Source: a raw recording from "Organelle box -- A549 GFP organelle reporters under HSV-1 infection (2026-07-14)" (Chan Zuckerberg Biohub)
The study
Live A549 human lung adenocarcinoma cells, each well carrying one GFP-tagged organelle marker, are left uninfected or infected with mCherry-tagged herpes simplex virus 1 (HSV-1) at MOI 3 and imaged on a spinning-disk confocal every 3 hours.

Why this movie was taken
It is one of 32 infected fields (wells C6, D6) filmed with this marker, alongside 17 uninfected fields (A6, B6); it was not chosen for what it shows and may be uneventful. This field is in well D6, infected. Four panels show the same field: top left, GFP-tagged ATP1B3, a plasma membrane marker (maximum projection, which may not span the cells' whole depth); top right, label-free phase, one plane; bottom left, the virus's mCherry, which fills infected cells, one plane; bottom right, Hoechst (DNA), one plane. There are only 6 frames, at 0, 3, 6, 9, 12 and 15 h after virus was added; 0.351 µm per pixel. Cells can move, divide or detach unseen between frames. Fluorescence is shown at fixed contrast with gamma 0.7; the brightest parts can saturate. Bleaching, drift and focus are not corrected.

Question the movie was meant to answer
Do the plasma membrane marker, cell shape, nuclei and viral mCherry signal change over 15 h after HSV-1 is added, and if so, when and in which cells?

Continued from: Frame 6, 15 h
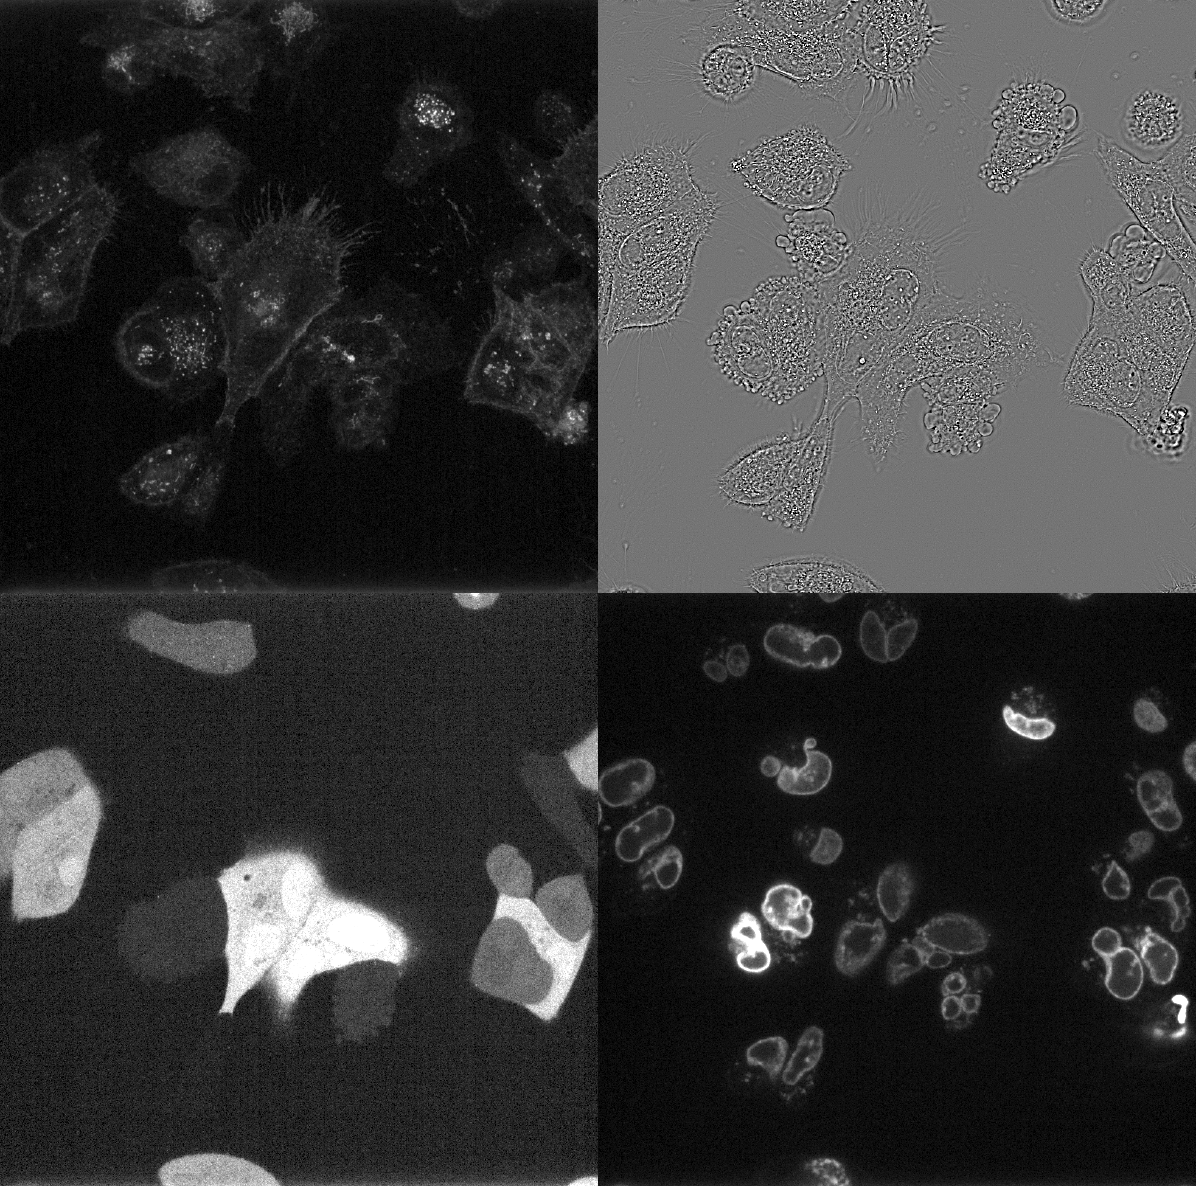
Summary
HSV-1 delivers its genome to the nucleus, where viral expression and replication remodel host chromatin; ATP1B3-GFP meanwhile reports the host surface and endocytic or secretory membranes. At 0 h the A549 cells formed a mostly joined sheet without detectable mCherry. By 3 h some contacts were loosening and ATP1B3 was dimmer, still without mCherry. Expression first appeared at 6 h in three cells, two of them cut by the field's edges; in the complete one, chromatin was drawn into a rim, as expected of a replication compartment. More cells became positive at 9 h. By 12 h the earliest complete cell had doubled its 9 h signal, while the central pair and a small left-hand cell climbed more steeply, and by 15 h the central pair was at or near saturation. This stagger probably reflects differences in viral dose, entry time or host response. Meanwhile, the sheet broke into contracted clusters joined by few contacts, with retraction fibres left behind: cell cover fell from about 84% to 53% of the field, whereas three uninfected fields closed to 94–100%. ATP1B3 nevertheless still marked infected-cell borders and spiky edges, while some cells gathered it into perinuclear clusters. Several cells, including the one with the C-shaped nucleus, stayed mCherry-negative throughout.

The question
Largely answered. Viral mCherry clearly changes: absent at 0 and 3 h, faint in three cells at 6 h, in several more at 9 h, then stronger and wider at 12 and 15 h. Nuclei acquire chromatin rims from 6 h in the first complete positive cell; by 15 h most well-defined nuclei are rimmed, including most mCherry-negative ones, against at most 3% in three uninfected fields. Cell shape begins to change by 3 h, before detectable mCherry, and later fails to track it: the brightest cells stay spread at 15 h while negative cells bleb. ATP1B3 within cells falls by about 75%, against 36–38% in uninfected fields, so bleaching or other common effects explain only part of the loss; thinner margins, altered trafficking or reduced host synthesis could supply the rest. It falls in both mCherry-positive and negative areas, and becomes more clustered in some cells. Two other infected fields, one in another well, also dim, contract and gain rims, so these changes belong to the infected wells. Whether each affected negative cell is itself infected remains open.

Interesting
1. Infected neighbours may fuse selectively. At the left, a small bright cell at 12 h seems to share one mCherry-filled body with a previously negative neighbour at 15 h, and the ATP1B3 border between them is lost, whereas the right-hand cluster keeps sharp mCherry boundaries, arguing against cytoplasmic mixing there. Confidence in fusion is low to moderate: signal rose too much for mixing alone, and engulfment or overlap with rapid new expression could look similar. Minute-scale z-stacks and glycoprotein B-null virus would test it.

2. Mixed responses may lie behind mCherry negativity. The C-shaped-nucleus cell and others contract or show rims without mCherry. Uninfected wells given the same dye and imaging layout do not, so dye or light stress alone is unlikely; silenced, slow or abortive infection, or bystander signalling, remain. In fibroblasts, most cells lacking a viral reporter still carried some viral transcripts [PMC6570482]. Staining ICP4 and viral DNA would separate these.

3. Hoechst-positive cytoplasmic puncta and clustered ATP1B3 puncta share the region beside the nucleus of the upper-right mCherry-negative cell at 9–15 h, but individual puncta largely do not coincide. Faint Hoechst puncta also occur beside nuclei in uninfected cells, so they are not specific to infection, and may be dye or DNA held in lysosomes. What stands out is the ATP1B3 clustering, perhaps in neighbouring endosomes. LAMP1, EEA1 and DNA labelling in confocal stacks would test it.

